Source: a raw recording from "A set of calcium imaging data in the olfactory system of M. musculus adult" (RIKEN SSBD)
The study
The collection holds in vivo two-photon GCaMP recordings from the adult mouse olfactory system (sensory neurons, their axon terminals in glomeruli, and mitral/tufted cells), made to compare activity during nasal airflow (natural, artificial sniffing or continuous) and during odors at several dilutions.

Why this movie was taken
It is one trial of many, not chosen for what it shows. It films the olfactory bulb of a living mouse; mitral/tufted dendrites in glomeruli are inferred, and the GCaMP variant and genotype are not given. File labels imply octylamine 1:100 with continuous airflow instead of sniff pulses (periodic-airflow trials also exist); the odor itself may be pulsed. Stimulus times are not recorded; onset near 54 s is only inferred from sampled trials of the series. Both panels show the same 509 x 24 µm strip, 0.66 µm per pixel, enlarged 3x. Top: gray fluorescence, fixed contrast, lightly smoothed. Bottom: dF/F against the 47-52 s mean, blurred by 4 µm: black no change, red +30%, yellow +80%, white +150% or more, blue -25%, cyan -50%. 207 frames, 0.106 s apart, each averaging 3 scans, cover 47.0-68.8 s of 76 s. No motion or bleaching correction; detector offset not subtracted.

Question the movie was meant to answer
Does calcium signal in this strip change around octylamine presentation under continuous airflow, and if so where, when and in which direction?

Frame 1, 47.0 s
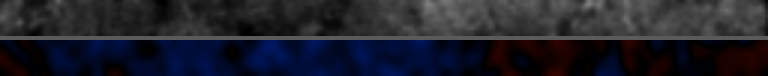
In the olfactory bulb, sensory axons carrying one odorant receptor type converge on a glomerulus, where they release glutamate onto the apical tufts of mitral and tufted cells. Periglomerular and short-axon cells in and around the glomeruli tune that transfer, and can suppress some glomeruli while others are driven. GCaMP, here probably in mitral/tufted dendrites, brightens when calcium enters during depolarization and spiking. Sniffing normally delivers odor in pulses, and because sensory neurons also respond to airflow pressure, it imposes a rhythm even without odor. Continuous airflow should weaken that pacing, so this trial asks how octylamine, an amine, changes calcium without it.

The tissue is now in its ongoing pre-odor state, about 7 s before the inferred onset. Resting fluorescence is mottled, as expected of fine dendritic neuropil, and brighter in one half of the strip, which may reflect denser dendrites, more indicator or higher resting calcium. The dimmer half sits slightly below its own 47-52 s mean, while patches of the brighter half sit slightly above. These shallow, broad departures probably reflect spontaneous activity, and no glomerulus-sized hotspot stands out. Slight tissue movement could contribute, and one frame cannot separate them.

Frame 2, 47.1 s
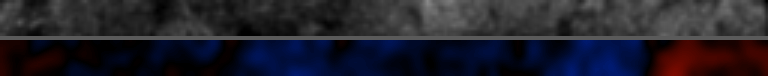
The bulb is still in its pre-odor state, but fluorescence has redistributed within a tenth of a second. A stretch of neuropil at one end of the brighter half, about 75 µm long and so roughly glomerulus-sized, is now modestly above its 47-52 s mean, by about 8%. The neighbouring 50-60 µm has gone from near its mean to about 7% below it, while much of the dimmer half remains slightly low.

A rise this quick could be calcium entering the dendrites of mitral/tufted cells that share a glomerulus during a weak spontaneous burst. The adjacent fall could be calcium clearing after earlier activity in a neighbouring glomerulus, or a pause in its ongoing firing, although one step of 0.1 s is quick for GCaMP. The tissue shifts sideways by less than about 1 µm, so sliding of the mottled neuropil is a weak explanation; a small change of focus with heartbeat or breathing is not excluded. The changes need to recur within the same borders before they count as glomerular calcium.

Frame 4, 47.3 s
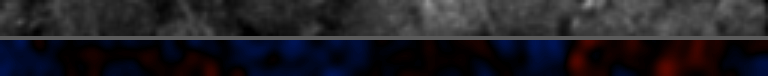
The bulb is still in its pre-odor state, and the candidate burst has not held together as one glomerular event. The outermost part of the raised neuropil fell to or below its mean within a tenth of a second, leaving a core some 20-40 µm wide that stays only about 5% up. Meanwhile the dimmed neighbour reversed in a single step after 47.2 s, and part of it now sits slightly above its mean. Mitral/tufted dendrites sharing a glomerulus receive common input and usually brighten together, so the shrinking first patch fits poorly with one strong shared burst.

Neighbouring stretches rise and fall separately, which suits weak, independent activity in adjacent glomeruli better than one sideways slip of the whole tissue. A small bright structure beside a dark gap, perhaps a vessel, brightens just where the signal rebounds; it could be a cell body or thick dendrite sharing that calcium, or something coming into focus. Three frames cannot settle this. The dimmer half is now a mix of slight rises and falls, so these fluctuations set the baseline an odor response must exceed.

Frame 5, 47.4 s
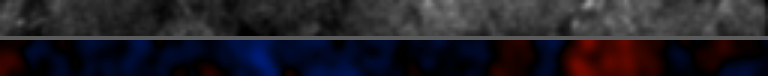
The neuropil that was dimmed at 47.1 s is now the brightest part of the strip relative to its mean, so the pre-odor tissue has produced a better candidate for a glomerular calcium rise than the earlier one. The rebound began as a small patch at 47.3 s and now fills about 60 µm fairly evenly, yet it averages only about +9%, with no point above roughly +15%. A small step across a glomerulus-sized territory would fit mitral/tufted tufts depolarizing together on shared spontaneous or airflow-driven input.

The core left from the first rise has meanwhile dropped back to about its mean, so it was not a sustained event. The dimmer half has dipped slightly again, by about 8% in one narrow band. Changes this small could be fluctuations in ongoing firing or slight changes of focus. If the same 60 µm rises again as a unit, that would favour a glomerulus; a rise shared across the whole strip would favour movement.

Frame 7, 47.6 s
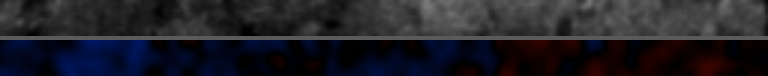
The pre-odor rise was brief: the neuropil raised at 47.4 s stayed near +9% for one more frame while a weaker rise spread to either side, making a raised zone about 130-140 µm wide. Mouse glomeruli have a median effective diameter of about 78 µm [PMC12686850], so this probably spans two or more of them, briefly up together. By 47.6 s most of it was back near its mean, leaving only faint patches. Weak mitral/tufted calcium could make such a small rise if the indicator is a fast GCaMP, but a change of focus remains possible because the signal is hardly larger than its surroundings.

In the dimmer half, the narrow dip recovered within a frame, and a different stretch about 60 µm wide then fell about 6% below its mean. That one also ends at definite borders, as if one glomerulus had briefly lost part of its ongoing calcium, but it is too small and short to name a cause. A convincing octylamine response should be far larger than these fluctuations of up to about 10% and should recur or persist within one territory.

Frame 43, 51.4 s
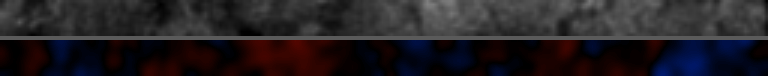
The tissue is still in its pre-odor state, and nearly four seconds on it shows no sustained change: the resting mottling, the brighter half and the dark gap that may be a vessel all remain in place, without obvious net drift or fading.

The territory across that gap from the earlier candidate rise swung from about -9% at 50.8 s to +7% at 51.0 s, was back near its mean by 51.1 s, dipped again and is now slightly up. The candidate territory itself followed a different course, dipping to about -7% at 51.2 s. Such flickers recur in the same blocks of neuropil, some 50-60 µm wide, and adjoining blocks do not move together. That favours weak spontaneous or airflow-driven activity within individual glomeruli over a shift of the whole tissue, whose sideways movement stays under about 1 µm; small focus changes or light absorption by the vessel may add to it. No steady 0.6 s beat appears.

In the dimmer half, a patch about 65 µm wide has been raised by 3-6% since about 51.2 s. Weak spontaneous dendritic calcium could do this, but the patch is no stronger than the surrounding flicker, so it does not yet count as an event.

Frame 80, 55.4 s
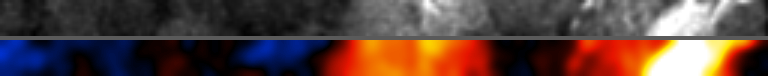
The octylamine response has probably begun: from about 54.8 s, after more than three further seconds of flicker mostly within 10%, separate territories fill with calcium while the neuropil between them stays flat or falls. Their sharp, stationary borders suit glomeruli, each pooling input from one receptor type, and rule out movement as the main cause.

In the dimmer half, a territory about 70 µm wide jumps to roughly +70-80% within a frame, then returns to baseline by about 55.3 s, halving in about 0.15 s. An oblique territory near the opposite end starts in that same frame but passes +150% and stays there, clipping the display. A central one, about 100-110 µm wide and possibly two glomeruli, starts a frame later, peaks near +100% at 55.1 s and is declining. Neuropil beside the oblique territory follows, reaching about +30% only near 55.4 s.

The strip end next to the first territory meanwhile sinks to about -15%, so suppression develops within half a second, probably through inhibition of ongoing firing. The staggered timing probably reflects differing receptor sensitivity and local inhibition; the brief first response might instead be to a pressure step at valve opening.

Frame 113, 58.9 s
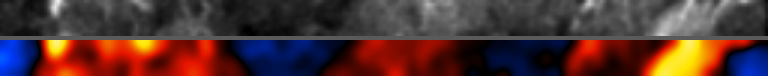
The odor-driven bulb now pulses to a regular beat of 0.6 s shared across its responsive glomeruli. The territory in the dimmer half refilled from 55.6 s, so its first jump was not only a pressure step, and its second burst, near +110%, is the largest. It falls almost to baseline by 58.4 s, refills within a frame at 58.6 s, then decays. The central territory keeps the same beat about 0.06 s later, its peaks shrinking from about +100% to +30%. A neighbour of the dimmer-half territory, about 45 µm wide, joins more weakly, reaching +25-30%.

The oblique territory is not simply tonic: as its clipped plateau fades, it pulses between about +60% and +95%, some 0.2 s behind. Neuropil beside it bursts less regularly, nearly opposite in phase to the dimmer-half territory. Differences in odor sensitivity and inhibition may set these lags.

Such regular, shared timing points to odor arriving in pulses. Another continuous-airflow trial of this series keeps the same beat, and its periodic trials use a 0.6 s sniff, so valve pulsing is more likely than breathing or intrinsic bursting of external tufted cells. In rats, continuous clean airflow induced no slow bulbar rhythm [PMC3027679].

Small spots that stay bright between bursts are probably juxtaglomerular cell bodies or thick dendrites clearing calcium slowly. Both ends of the strip and a gap before the central territory stay mostly below baseline, suggesting inhibition of tonic firing, though focus drift could contribute.

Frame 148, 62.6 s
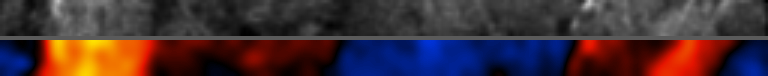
The odor-driven rhythm has stopped, and a different pattern has taken its place. The dimmer-half, neighbouring and central territories fire their last paced burst together near 60.5 s, about 6 s and ten beats after the response began. The dimmer-half territory then dips to about -12% near 61.2 s, the central one reaches about -19%, and the weaker neighbour returns to baseline. So sudden a shared stop most likely marks odor offset, although no valve signal confirms it.

From about 61.4 s the dimmer-half territory refills without pulsing, evenly across its width, climbing to about +50-55%. Its mitral/tufted tufts probably fire steadily now, as an offset response or rebound. Some bulbar neurons respond to odor offset, with latency following odor duration [PMC3578271]. The gap before the central territory, suppressed until now, also crosses its baseline near 61.1 s, pulses to about +20% near 62.4 s and fades.

The central territory stays near -15%, suggesting inhibition or a post-burst silence. The oblique territory drops from about +95% at the last burst to about +25% by 61.9 s and then fluctuates near +30-40%. Neuropil beside it goes on bursting, near 60.8 and 61.7 s, off the earlier beat. Opposite changes within fixed borders favour neural activity over focus drift.

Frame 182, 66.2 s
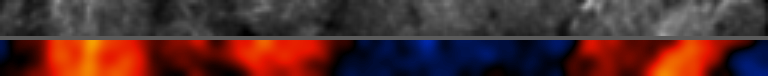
Glomerular activity has settled into slow after-activity rather than a shared beat. The territory in the dimmer half peaked near +60% at 63 s and has eased to about +40%, so its mitral/tufted tufts are probably still firing, less intensely. A thin bright process within it stays higher, probably a dendrite holding more calcium.

The gap before the central territory is better read as a late-recruited glomerulus: about 60 µm wide, suppressed while the others pulsed and now fairly evenly raised to about +30-35%. An offset response or rebound from inhibition would explain its timing better than slowly building odor input. The central territory recovers from about -14% to -5%, and the suppressed strip end returns to baseline, as if inhibition is waning.

Neuropil beside the oblique territory still bursts, reaching about +40% near 65.9 s, but at uneven intervals of roughly 0.4-1.4 s. The oblique territory fluctuates too, dipping to about +15% at 65.5 s and returning to about +40%, partly together with its neighbour, so the two have no fixed opposite phase. Without the 0.6 s pacing, this looks like activity after the odor pulses, though lingering odor cannot be excluded.

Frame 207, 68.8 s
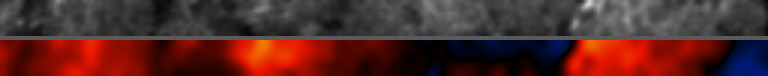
After-activity persists about 14 s after the inferred onset and some 8 s after the shared pulsing stopped. The neuropil beside the oblique territory, about 50-60 µm wide and probably a glomerulus of its own, now bursts most strongly. It averages about +47% at 68.2 s, more at one bright spot, falls to about +20% within 0.3 s and climbs again at 68.8 s. Its burst spacing here ranges from about 0.35 to 0.95 s, unlike the regular beat during the odor pulses, so spontaneous or network-driven bursting is more likely than external pacing.

The oblique territory flares to about +50% at 67.8 s, then dwindles to about +15-20%. The one in the dimmer half declines from about +40% through +30% to +20%, so its mitral/tufted firing is probably waning. The late-recruited glomerulus stays near +30-40%, a lasting after-response. The central territory has come back close to baseline, consistent with inhibition wearing off.

Calcium therefore changes in both directions from the inferred onset, in distinct territories: paced bursts and suppression first, then slow activity that outlasts them by many seconds. Without stimulus times this movie alone cannot prove that octylamine caused it.

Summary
Each glomerulus pools sensory axons of one receptor type and drives mitral/tufted tufts, while local interneurons can suppress neighbours; GCaMP probably reports calcium in those tufts. From 47.0 to about 54.7 s, the tissue showed only weak flicker, mostly within 10%, in blocks whose borders largely match the later odor territories; spontaneous glomerular activity probably contributes, with small focus shifts possible. At about 54.8 s, glomerulus-sized territories lit up. The one in the dimmer half fired ten bursts 0.6 s apart; the central one kept the same beat 0.06 s later while its peaks shrank from about +100% to +25%. The oblique territory passed +150%, then pulsed on a declining plateau. Other stretches fell, to about -20% at one strip end. The pulsing stopped across territories near 60.7 s, most likely at odor offset. The dimmer-half territory dipped to -12%, then refilled smoothly to about +60% near 63 s and waned to +20%. A glomerulus suppressed during the pulses rose to +30-40%, and the central one sank to about -19% before recovering. Neuropil beside the oblique territory burst irregularly to the end.

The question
Yes, for timing, place and direction. Rises fall in the dimmer-half, central and oblique territories from 54.8 s, with weaker ones beside two of them; decreases fall at one strip end, in the gap before the central territory and, after 60.7 s, in the central territory itself. Changes last to 68.8 s. A second continuous-airflow trial of this series repeats the sequence closely, so it is reproducible. Whether octylamine itself caused it remains unproven without stimulus times or a blank trial.

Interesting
1. Bursts come every 0.60 s, with hardly any jitter in the central territory, although no such beat precedes onset or outlasts 60.7 s. Periodic-airflow trials, sniffed every 0.6 s, show that beat in the central territory before odor too. Pulsed odor in steady airflow is therefore the likeliest pacemaker, though breathing and external tufted bursting are not formally excluded. Logging the valve and odor with a photoionization detector would settle this.

2. The shared stop, dip and smooth refilling look like an offset response. I am fairly confident, because ten beats fill the 6 s before it and all four trials compared switch alike; other work describes bulbar neurons that follow odor offset [PMC3578271]. Varying odor duration would test it.

3. Airflow pattern may change which glomeruli respond. In both periodic trials the dimmer-half territory fires strongly only at first and is then suppressed until after the pulses, while its neighbour pulses more strongly than here. Shifting lateral inhibition or altered receptor drive could explain that; both are guesses. Imaging sensory axon terminals separately and silencing periglomerular or short-axon cells would tell them apart.

